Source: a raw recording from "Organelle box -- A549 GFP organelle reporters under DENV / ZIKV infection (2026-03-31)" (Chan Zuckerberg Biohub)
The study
Live A549 human lung adenocarcinoma cells, each well carrying one GFP-tagged organelle marker, were filmed in 3D every 6 h on a spinning-disk confocal in two uninfected wells, one Dengue-virus well and one Zika-virus well. It is a collection for comparing organelles across conditions; nobody chose this field for what it shows.

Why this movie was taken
It is one of 17 uninfected control fields for this marker (wells A2 and B2; this one is B2). Left: GFP-TOMM20, marking the mitochondrial outer membrane, as a maximum projection that may not span the cells' whole depth; gamma 0.7, fixed contrast, brightest parts can saturate. Right: the same field in label-free phase, reconstructed from brightfield, one plane only. Both panels are grey. No nuclear, membrane or infection channel is shown. 0.352 µm per pixel. Only 4 frames, at 0, 6, 12 and 18 h after the first; in the infected wells filming began an unspecified few hours after virus was added. Cells can move, divide or detach unseen between frames. Bleaching, drift and focus are uncorrected. Fields of one well may overlap and are not independent replicates.

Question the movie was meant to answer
Without virus, what do the mitochondria and the cells look like over 18 h, and what, if anything, changes, as a baseline for the infected wells?

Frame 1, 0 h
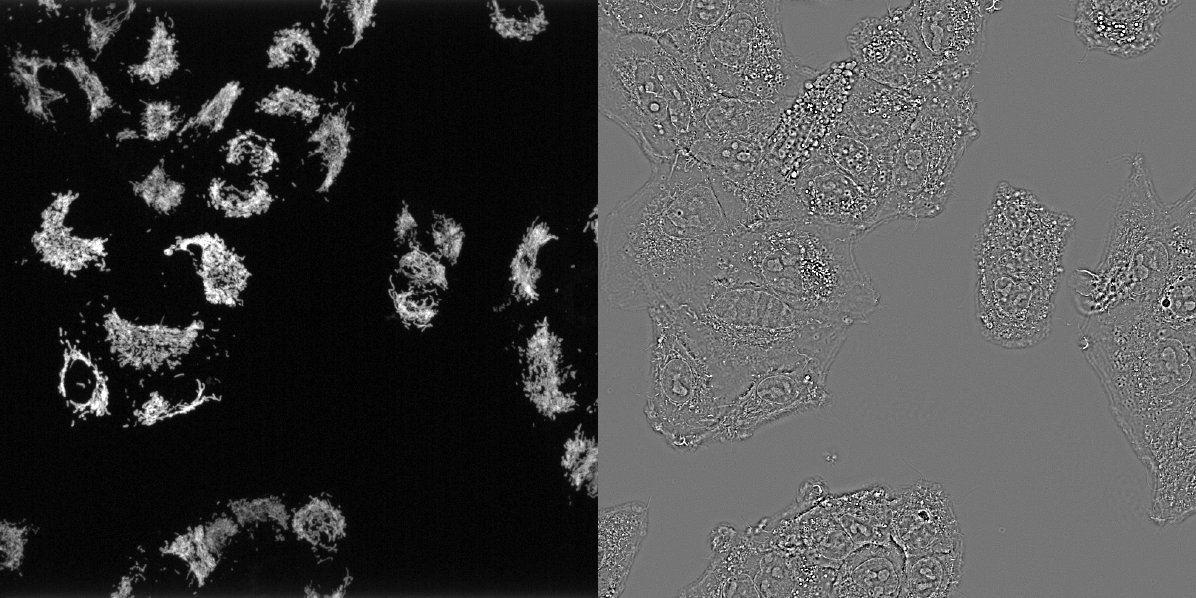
These A549 cells, an epithelial line from lung adenocarcinoma, carry GFP-TOMM20, a receptor of the import complex that brings nuclear-encoded proteins through the mitochondrial outer membrane. The marker reports where mitochondria are and their shape, not their membrane potential or ATP output. In mammalian cells generally, fusion and fission continually remodel these organelles, while motors carry them along microtubules. Flaviviruses have been reported to disturb this balance, so this uninfected well shows how much shape and position vary without virus.

At the start the cells are spread and attached, forming islands with open space to grow or migrate into. Their mitochondria are dense tangles of short rods and longer threads, gathered near the nucleus as crescents, one-sided caps or, in one lower-left cell, a ring around it. Only scattered short mitochondria reach the thin outer cytoplasm, a layout probably set by microtubules radiating from near the nucleus. Neighbours already differ: some hold compact, fragment-like pieces and others fine threads, so fragmented-looking mitochondria alone would not signal infection. Several cells are packed with round vesicles, possibly lipid droplets or lamellar bodies; in the most crowded, an elongated cell in the upper island, the mitochondria run along its long axis. I see no clearly rounded mitotic cell and no widespread detachment.

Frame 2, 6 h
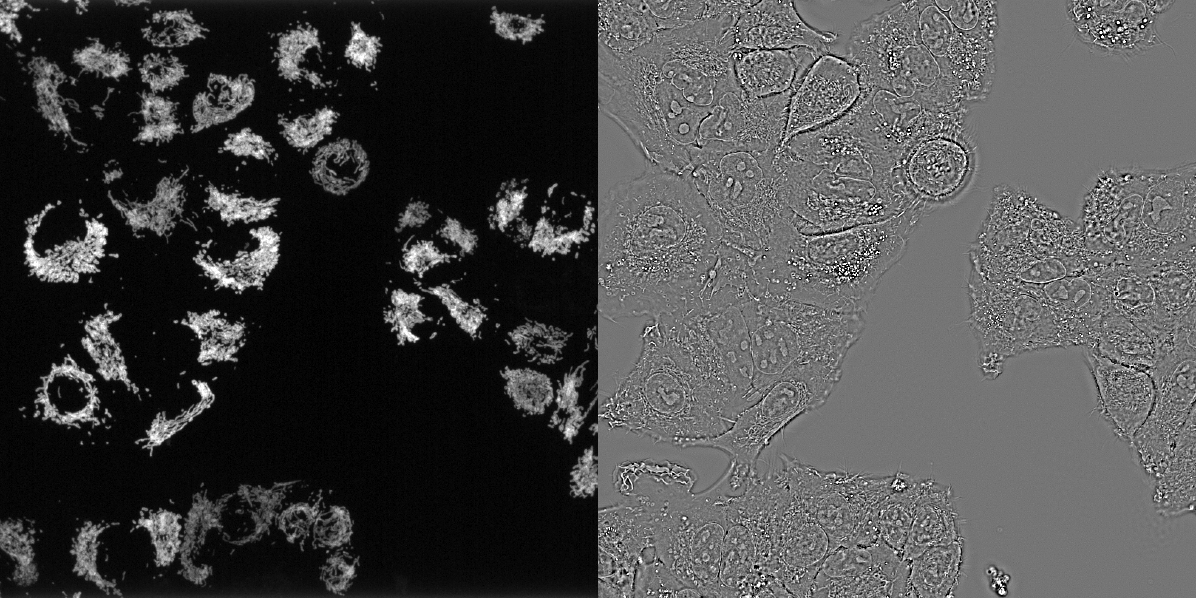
Over these 6 h the uninfected cells keep growing and moving while their mitochondria stay clustered near the nucleus, and cells and their spread margins now cover about 67% of the field, up from 56%. In the lower part of the left island, one broad mitochondrial cap beside a single large nuclear outline has been replaced by two clusters flanking two nuclei pressed side by side. Recent division, with mitochondria shared between daughters, is likely, though one binucleate cell or overlapping neighbours could look the same. The small isolated group on the right now lies against the neighbouring island. The lower island has widened sideways, and a tapered cell of the left island reaches down to touch it, the first bridge between them.

At the upper island's edge one cell has rounded up, its mitochondria a ring of fine threads around a dark centre. It could be entering mitosis or losing adhesion; mitochondria usually fragment in mitosis (PMC8595210), so the threads do not settle it. Two cells inside the upper island and one in the right-hand island are thick and bright-rimmed without being fully round, so partial rounding is not unusual here. One of them, tapered and with finer granules, occupies the place of the vesicle-packed elongated cell and may be that cell contracted. The large crescent cell at the left island's edge is still crowded with vesicles.

The lower-left cell keeps its mitochondrial ring, so this layout can persist. I see no field-wide fragmentation or collapse.

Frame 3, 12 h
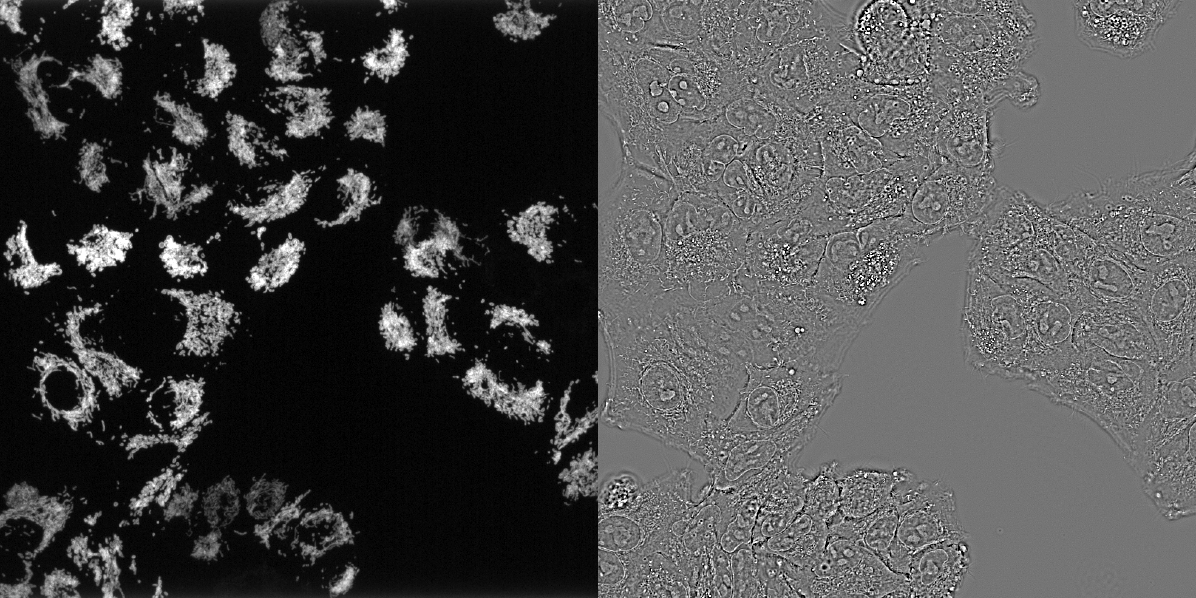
The uninfected cells keep proliferating and spreading until the upper, right-hand and lower islands form one connected sheet, covering about 73% of the field; only open gaps and an isolated cell at the top remain apart. The upper island holds more, smaller mitochondrial clusters. Where two large cells each had one broad mitochondrial crescent, there are now about four compact clusters, each beside its own nucleus or nuclei, suggesting that two cells divided and shared out their mitochondria. The rounded edge cell is gone and two flattened cells occupy its area, which favours mitosis over detachment but does not prove it. A newly rounded cell with dimmer mitochondria sits at the upper border, and a small, round, coarsely granular body with faint TOMM20 signal sits at the left end of the lower island, perhaps a rounded or dying cell.

The compact clusters contain short, swollen-looking mitochondria, some outlined by TOMM20 as tiny rings, while nearby cells keep threads. Mitotic fission with incomplete re-fusion could contribute, but the earlier crescents already held short, broad rods, and these clusters are bright enough to saturate in places, which exaggerates thickness. Stress or imaging light remains possible. The cluster at the island's edge lies in a vesicle-crowded cell, as the crescent there did before, so it probably inherited that state. Local short-rod shapes and rounding therefore belong to the no-virus baseline. The lower-left ring persists, and I see no field-wide collapse.

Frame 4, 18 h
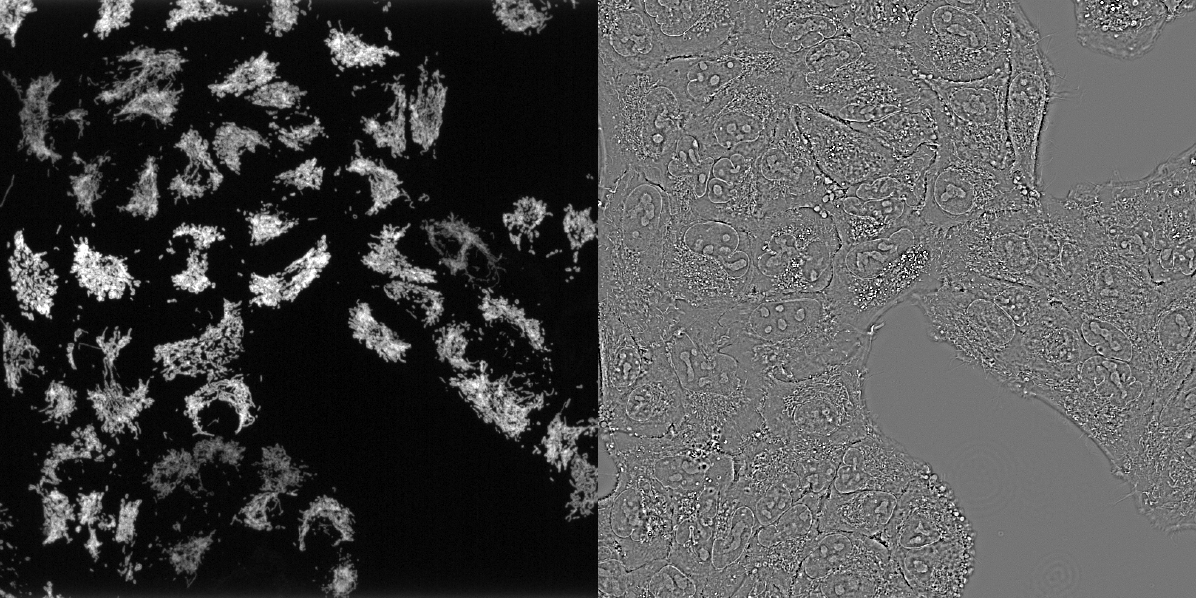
The already connected sheet keeps filling in: cells now cover about 80% of the field, the gap at the left between the upper and lower islands has almost closed, and contact with the right-hand island has broadened, leaving one open wedge between the islands. Migration and spreading, probably with further division, would account for this. The rounded cell at the upper border is gone and flattened cells cover its area. Mitosis or rounding followed by re-spreading fits, but I cannot trace the cell. The small granular body by the lower island is also gone; whether it re-spread or was lost is not shown.

Mitochondrial shape remains mixed. Fine threads fill some cells of the upper island, the broad cluster in the left island stays net-like, as it already looked 6 h earlier, and the compact clusters still hold short, broad pieces, slightly less swollen-looking. A modest recovery of fusion in those cells is possible, but lower brightness or focus could give the same impression. The vesicle-crowded edge cell stays attached, its mitochondria now a longer band, so that state was not promptly lethal. An elongated cell at the upper edge holds mitochondria along its axis, probably following microtubules.

The lower-left ring is no longer recognisable. Two nuclei, each smaller than the one it encircled, lie there with their own mitochondrial clusters, so division is likely, though a neighbour moving in is possible. Over 18 h, the baseline is growing confluence with varied, changing mitochondrial layouts, without field-wide collapse.

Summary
Uninfected A549 cells grow as spreading epithelial islands. Their mitochondria, outlined by GFP-TOMM20, sit mostly near the nucleus, with shape and position set by the general balance of fusion, fission and microtubule transport. At 0 h separate islands, covering about 56% of the field, held crescents, caps and one clear ring of rods and threads. By 6 h one broad cap had given way to two clusters flanking two nuclei, an edge cell had rounded up with its mitochondria in a ring, and the left island had touched the lower one. By 12 h flattened cells occupied the rounded cell's area, another rounded cell had appeared, two large crescents had been replaced by about four compact clusters, some with short, swollen-looking mitochondria, and the main islands had joined. Division probably explains much of this, but no cell was followed through it. By 18 h the sheet covered about 80% of the field, and the lower-left ring had been replaced by two smaller nuclei with their own clusters. Mitochondrial clusters rose about one-and-a-half-fold, from roughly 35 to 55, though these are not exact cell counts and cells could enter from outside the field.

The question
Partly answered. Without virus, nearly all cells stay attached and spread, with mitochondria clustered near nuclei and marked differences between neighbours. The clear change is growing confluence. It is not peculiar to this field: cell cover rose from about 56 to 77% in another field of this well, where one cell was caught pinched in two, and from 48 to 68% in a field of the other uninfected well. One Dengue-well and one Zika-well field also filled in, so growing cover alone does not mark the absence of virus. Short, broad mitochondria, rounded cells at 6 and 12 h, and vesicle-crowded cells in every frame show that none of these alone would indicate infection. No field-wide fragmentation or collapse appeared. A small granular round body at 12 h, gone by 18 h, means that losing an occasional cell cannot be excluded. Six-hour gaps hide divisions, deaths and fusion–fission events, and TOMM20 does not report function. The normal range needs all the control fields, analysed by well and compared at similar crowding.

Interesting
1. The brightest cells hold short, broad mitochondria in every frame, looking most swollen at 12 h, while neighbours keep threads. Because the likely parent cells already had short pieces, division alone is not a full explanation; a lasting difference between cells, high reporter level, or stress, including from imaging, could contribute, and saturation exaggerates the swelling. Minute-scale imaging with a DNA marker and a membrane-potential dye, at several light doses and reporter levels, would separate these.

2. Vesicle crowding differs strongly between cells and can persist: the edge of the left island has a vesicle-crowded cell in all four frames, probably one lineage, while the crowded elongated cell of 0 h is not seen in that state again. It could mean lipid storage, lamellar bodies or degradative vacuoles. In long-term A549 cultures plain lipid droplets came well before lamellar bodies, which were seen at about three weeks (PMC5085087), so droplets are the likelier guess in growing cells. Neutral-lipid, lysosome and ABCA3 labelling, or electron microscopy, would test it.

3. Several cells of the lower island have dim TOMM20 signal throughout, from 0 to 18 h; the island's typical mitochondrial signal is about half to two-thirds of that elsewhere. Unequal reporter expression or lower mitochondrial content could explain this, but so could cell height or focus. I am unsure. Full-depth stacks with antibody staining for endogenous TOMM20 and a matrix protein would distinguish them.

